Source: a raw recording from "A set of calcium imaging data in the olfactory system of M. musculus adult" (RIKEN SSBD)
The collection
Two-photon GCaMP imaging in living adult mice of olfactory sensory neurons (cell bodies or axon terminals) and mitral/tufted cell dendrites in olfactory bulb glomeruli, under controlled nasal airflow and odor presentation. Series vary airflow rate, odor, dilution, and periodic versus continuous airflow.

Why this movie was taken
It is one trial of an increased-airflow series. The field is olfactory bulb glomeruli; the mitral/tufted dendrite label is inferred, and the GCaMP variant and flow rates are not recorded. Artificial sniffing is inferred at one cycle per 0.6 s. Stimulus times are not recorded; onset near 43 s is inferred from sampled trials of this series, and the end is unknown. Both panels show the same 509 x 24 µm strip (0.66 µm per pixel, enlarged 3x). Top: fluorescence in gray, fixed contrast. Bottom: dF/F against the 36-41 s mean, blurred 4 µm: black no change, red +30%, yellow +80%, white +150% or more, blue -25%, cyan -50%. There are 264 frames, 0.106 s apart, each the mean of 3 scans, covering 36.0-63.9 s of a 70 s recording. No motion or bleaching correction; detector offset not subtracted. Tissue movement can therefore mimic signal changes, and dim areas give unreliable dF/F.

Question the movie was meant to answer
Does glomerular calcium signal change when nasal airflow is increased, and if so where, when, and with what relation to the sniff cycle?

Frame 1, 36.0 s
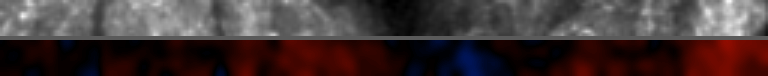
Mitral and tufted cells, the output neurons of the olfactory bulb, probably carry the GCaMP here, so the signal would report calcium in the dendritic tufts they send into glomeruli. Each glomerulus gathers axons from sensory neurons expressing the same odorant receptor. Those axons release glutamate onto the tufts, while local interneurons limit the drive. Each inhalation can therefore produce a calcium pulse, and other work shows that many mouse sensory neurons also respond to the mechanical force of airflow, with airflow responses in roughly half of the glomeruli studied [PMC13116878]. Raising the flow tests whether that drive reaches the output neurons, and in which glomeruli.

The bulb is now in its baseline period, about 7 s before the inferred onset. Several patches of bright, mottled neuropil, probably separate glomeruli, are divided by narrow dark seams and one wide dim gap, which may be a vessel or sparsely labelled tissue. Calcium is already uneven: the bright glomerulus at the end of the strip beyond the gap stands roughly 10–15% above its own baseline mean, and neuropil on the near side of the gap is raised by about 8%. This may be one phase of sniff-locked activity, but a single frame cannot show a rhythm. The apparent drop beside the gap lies in dim tissue and is unreliable.

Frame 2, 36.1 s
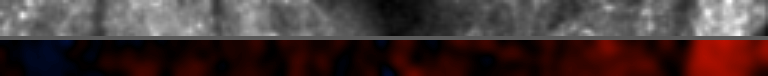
The dendritic tufts in the bright glomerulus at the far end still hold raised calcium, which edges up from about 13% to about 18% above their baseline mean. They may be on the rising side of a sniff-driven pulse, as receptor axons release glutamate and calcium enters the tufts. However, 0.1 s is only about a sixth of the inferred sniff cycle, and this step is small enough to be frame-to-frame fluctuation.

The other glomeruli do not rise together. Neuropil on the near side of the gap falls back toward baseline, while neuropil between the gap and the bright glomerulus stays mildly raised, at 5–8%. Different sniff phases in different glomeruli could produce this. The tissue at the gap's sloping edge shifts sideways by only about half a micron, so sideways movement is a weak explanation for a fall across the whole near-side patch, though movement in depth is still possible. The earlier apparent drop beyond the gap has vanished, supporting the view that it was unreliable.

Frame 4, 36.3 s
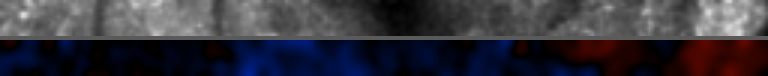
The tufts in the bright far-end glomerulus are losing calcium: their signal steps down over two frames from about 18% to about 8% above baseline. The 36.1 s frame therefore looks closer to the crest of a pulse than to its rising side. Probably receptor axon input is waning between inhalations, interneurons are curbing further release, and pumps and exchangers are clearing calcium from the dendrites. The indicator's own unbinding would slow the visible fall.

Most other neuropil declines too, with tissue on either side of the gap slipping to about 3–6% below its mean, while a patch just before the bright glomerulus stays barely raised. Because that mean averages peaks and troughs, such dips could be ordinary sniff troughs rather than active inhibition. A drop shared by so many glomeruli fits common respiratory drive, but a small focus shift could also dim them together. Recurrence near 0.6 s would favour sniff locking, though breathing movement could repeat as well.

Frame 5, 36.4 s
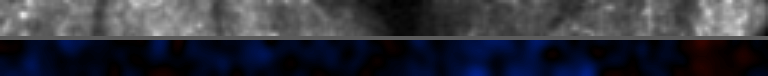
The tufts in the bright far-end glomerulus have now lost nearly all their extra calcium, dropping from about 8% to about 2% above their baseline mean. The patch just before it, still slightly raised a frame ago, has slipped to about 2% below its mean. From crest to here took about 0.3 s, half the inferred sniff cycle, as expected if receptor axon input has lapsed between inhalations. That is quick for a GCaMP signal, so it probably needs a fast indicator variant or some help from a focus shift. The glomerulus's bright spots barely move sideways, which argues against lateral drift there but not against movement in depth.

Neuropil on the near side of the gap had already dipped at 36.3 s and now partly recovers. The two sides may therefore be slightly out of phase, though these changes are only about 3%. A sniff-locked rhythm predicts the next crest at the far end near 36.7 s.

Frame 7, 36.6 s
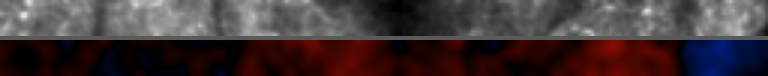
The glomeruli flanking the gap enter a calcium rise while the far-end glomerulus keeps emptying, so their tufts are no longer moving together. Neuropil on the near side of the gap climbs first, to about 8% above its mean at 36.5 s, and is still near there now. Tufts just beyond the gap are still low at 36.5 s and only now cross their mean, and the patch just before the far-end glomerulus reaches about 10%. Fresh glutamate release from receptor axons during another inhalation could explain this, with glomeruli driven at different latencies.

The near-side rise comes 0.5–0.6 s after that neuropil was raised at 36.0 s, which weakly supports sniff locking. The far-end tufts do not fit so simply: they have slipped to about 7% below their mean, whereas a strict 0.6 s repeat would already have them climbing. The crest I predicted near 36.7 s now looks doubtful.

Opposite changes argue against uniform dimming, but a tilt or depth shift could still brighten one glomerulus and dim another.

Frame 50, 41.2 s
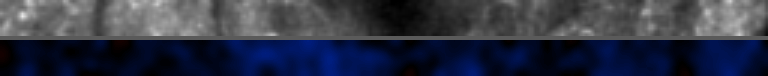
The bulb has not changed state over these 4.6 s, but its rhythm is now plain. Neuropil on the near side of the gap crests about every 0.60 s, swinging roughly 8–10% either side of its mean, as expected if each artificial sniff delivers a pulse of receptor input. In the latest cycle it leaves a trough at 40.6 s, crests near 40.8 s and is low again by 41.1 s. Tufts beyond the gap swing by about 5% and crest about 0.1 s later, perhaps because their receptor axons are driven later.

The far-end glomerulus does not follow this beat closely. It rises near 36.1, 37.4, 39.1 and 40.4 s, more slowly and less regularly, so its opposition to the others at 36.6 s was not a fixed phase relation. These later rises reach about 10%, less than the 18% at the start. By 41.2 s most tufts sit 2–10% below their means.

Breathing movement remains a rival, though a weaker one: the tissue shifts sideways by only about half a micron or less, and those shifts do not track the calcium pulses. Movement in depth is not excluded. A true airflow response should exceed this rhythm or alter its depth.

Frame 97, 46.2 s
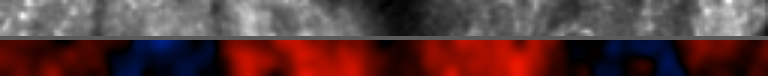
A strong calcium response has broken out across most of the strip, starting at about 43.1 s, close to the inferred airflow onset. Tufts in the outermost glomerulus and on the near side of the gap rise first, those beyond the gap about a frame later, and the far-end tufts, briefly about 16% low near 42.6 s, only at 43.3–43.4 s. Crests reach about 69% beyond the gap, 62% in the outermost glomerulus, 42% on the near side and 35% at the far end, all near 43.8–44.0 s. Stronger airflow probably drives many receptor types at once.

The glomeruli then part. The patch before the far end peaks at 37% at 43.3 s and is back to baseline by about 44.7 s, while the far-end tufts hold roughly 25–30%, with brief dips, until about 45.8 s. Tufts beyond the gap still crest near 41% at 45.8 s. The glomerulus between the seams never rises; its pulses almost vanish at first and it settles 2–4% low, which lateral inhibition could explain but does not show.

The response carries the sniff rhythm with little change of phase: near-side pulses continue every 0.6 s on a raised floor that falls back to baseline by 46.0 s. Calcium probably builds up between pulses. Response borders at the seams, with little sideways movement, weaken movement as the cause.

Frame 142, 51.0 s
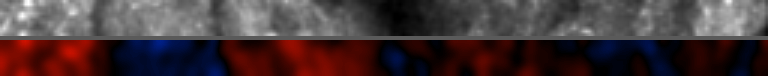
The airflow response is subsiding into sniff-paced pulses on a falling floor, except that the outermost glomerulus flares again. Tufts beyond the gap crest at 28–31% near 46.4 and 48.2 s but only about 20% by 50.0–50.5 s, and their troughs fall from about 10% almost to baseline, so calcium no longer builds up between pulses. Far-end tufts also touch baseline now, between irregular rises of up to about 20%. Their receptor axons may be adapting, or interneurons curbing release; the airflow could also have been reduced.

The outermost tufts had sunk to crests of roughly 10–16%, then climb to 23% at 49.9 s and 28% at 50.5 s, dropping to 7–10% between pulses. Renewed receptor input or lifted inhibition could do this; neighbours do not share it, so a general change in flow is less likely.

Near-side neuropil still pulses every 0.6 s, cresting at 50.3–50.4 s, dipping slightly below baseline and rising again by 51.0 s. Tufts beyond the gap follow by one to two frames, supporting the latency difference.

The glomerulus between the seams averages 2–3% below baseline with shallow pulses. Lateral inhibition is possible, as is slow drift or bleaching.

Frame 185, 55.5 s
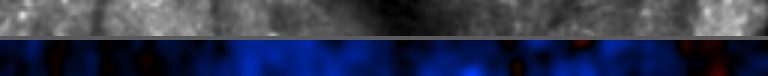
The airflow response ends abruptly at about 55.0 s, some 12 s after it began. Up to 54.8 s it is weak but alive: the outermost tufts still crest at 14–20% from 53.5 s, tufts beyond the gap at 14%, near-side neuropil at about 10% and far-end tufts at 14%. The next sniff brings almost nothing, about 2% in the outermost glomerulus and 1% beyond the gap at 55.2–55.3 s. Such a shared stop within about one sniff fits the airflow being turned down better than adaptation, which should differ between receptor types and already had, although the stimulus end is not recorded.

Sniffing itself continues. Near-side neuropil goes from a trough 8% low at 55.0 s to a crest of only 5% at 55.2 s, then to 13% below baseline by 55.5 s. Tufts beyond the gap are now about 7% low and the patch before the far end about 8% low, while the far-end tufts stay near baseline. Lower resting calcium, more local inhibition or a small focus shift could deepen the troughs.

The glomerulus between the seams has drifted back to baseline since about 52 s, with a pulse of 6% at 54.1 s. Recovery makes bleaching an unlikely cause of its earlier dip; easing lateral inhibition is possible.

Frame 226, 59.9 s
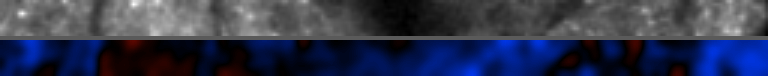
After the response, the glomeruli settle into an undershoot that one of them opposes. Near-side neuropil sinks to an average of about 12% below its mean near 57 s, tufts beyond the gap to about 10% and the outermost tufts to about 6%. Meanwhile the glomerulus between the seams, flat during the airflow, gives its strongest pulses of the movie, 9–13% from 55.9 to 57.8 s, fading to 5% by 58.9 s. It still reaches 11% at 59.5 s and is back to 2% by 59.8 s, and its rise stops at both seams. Release from lateral inhibition would fit this mirror-image pattern, as would rebound excitability; other work finds strong lateral inhibition between glomeruli to be sparse [PMC6367436].

Far-end tufts hold near baseline until 56.0 s, drop to 22% below it by 56.8 s, recover almost fully by 57.7 s and then stay about 11–25% low. They may have lost ongoing drive or be inhibited. Bright and dim parts of this glomerulus fade equally, so this is not only diffuse neuropil dimming.

The tissue itself shifts near 58 s, by up to about half a micron sideways with a change in fine texture, so later levels are less certain. That includes the 14% rise in the patch before the far end at 58.3 s. The undershoot, the between-seams pulses and the first far-end drop precede this shift.

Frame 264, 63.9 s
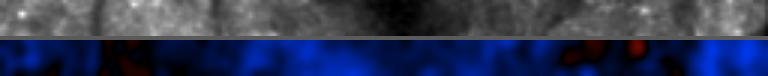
The bulb ends the recording in weak, sniff-paced activity, with no renewed airflow response. Near-side neuropil rises from about 11% below its mean at 63.3 s to 3% below at 63.6 s, then falls to 13% below by 63.9 s. Tufts beyond the gap crest about a frame later, still about 4% under their mean, which again fits later receptor input.

The glomerulus between the seams crests at only about 4% at 63.7 s and returns to baseline, much like its baseline pulses. Its strong pulses after the response have therefore died away over several seconds, as a temporary rebound would.

Far-end tufts have stayed 5–23% low since 60 s, still swinging more slowly than the sniffs. Lost tonic input or inhibition is possible. Bleaching is unlikely, because the drop was sudden and other glomeruli stayed near baseline, but the tissue has not returned to its earlier position and texture.

Overall, this trial shows a selective, temporary calcium increase from about 43.1 to 55.0 s, superimposed on a steady 0.6 s rhythm and followed by an undershoot in several glomeruli. The airflow times are not recorded, so the link to flow remains an inference.

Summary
Sensory neuron axons release glutamate onto mitral/tufted dendrites in glomeruli, while interneurons shape that drive. Each inhalation can therefore produce a calcium pulse. From 36 to 43 s, most glomeruli pulsed every 0.60 s, within about 10% of their means; the far-end glomerulus wandered more slowly.

At about 43.1 s calcium rose sharply in five of the six regions, first in the outermost glomerulus, on the near side of the gap and in the patch before the far end. Tufts beyond the gap followed a frame later and the far end at 43.3–43.4 s. Crests reached about 69% beyond the gap, 62% in the outermost glomerulus, 42% near side, 37% in the patch and 35% at the far end. The patch lasted about 1.5 s. The far end held roughly 25–35%, with dips to about 16%, until 45.8 s. The others declined over several seconds, and the outermost glomerulus flared again to 28% at 50.5 s.

The remaining response stopped within about one sniff at 55.0 s. Several glomeruli then fell 6–12% below baseline, while the one between the seams pulsed most strongly, to 13%. The far-end glomerulus dropped from 56.1 s and mostly stayed low.

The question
Yes, with caveats. Calcium rose from about 43.1 to 55.0 s everywhere except between the seams, where it stayed at or slightly below baseline. The onset is close to the inferred flow onset, but that time came from similar trials. The shared stop suggests the flow fell then, though no record confirms it.

The rhythm kept its 0.6 s period throughout, and the near-side phase changed by only about 20 ms at the onset. The response added a raised floor and, in some glomeruli, deeper pulses; it did not reset the rhythm. The steady period fits machine-paced sniffing, but the relation to inhalation is inferred because sniff phase is not recorded. The far end follows the rhythm only weakly. Sideways movement during the response was small and mostly did not track calcium, although the patch showed a modest correlation. Depth movement and blood-flow changes cannot be excluded in one uncorrected trial.

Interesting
1. The glomerulus between the seams mirrors its neighbours: its pulses shrink from about 2% in amplitude to under 1% at the onset, partly recover, then grow to about 4% after 55 s. Lateral inhibition and its release would explain this, though other work finds strong lateral inhibition sparse [PMC6367436]. Confidence is moderate for the pattern and low for the cause. Test by blocking GABA receptors and repeating the step.

2. Glomeruli differ in time course: a 1.5 s transient in the patch, a plateau at the far end, a late flare in the outermost glomerulus. Other work reports that airflow responses vary between glomeruli and that receptor types differ in mechanosensitivity [PMC13116878]. Confidence is high for the difference and low for its cause. Repeat trials while imaging axon terminals, with odor-free air.

3. The far-end glomerulus falls to about 22% below baseline between 56.1 and 56.8 s. It begins before the tissue shift near 58 s and fades bright and dim parts alike. Post-stimulus inhibition or lost drive is possible. Confidence is low to moderate, since depth movement could look similar. Test with recorded flow and a calcium-insensitive red marker.

4. Tufts beyond the gap crest about 0.12 s after near-side tufts, before, during and after the response, perhaps from later receptor input. Confidence in the lag is moderate, because it recurs over many cycles but is near one frame. Test with faster scans averaged by recorded sniff phase.

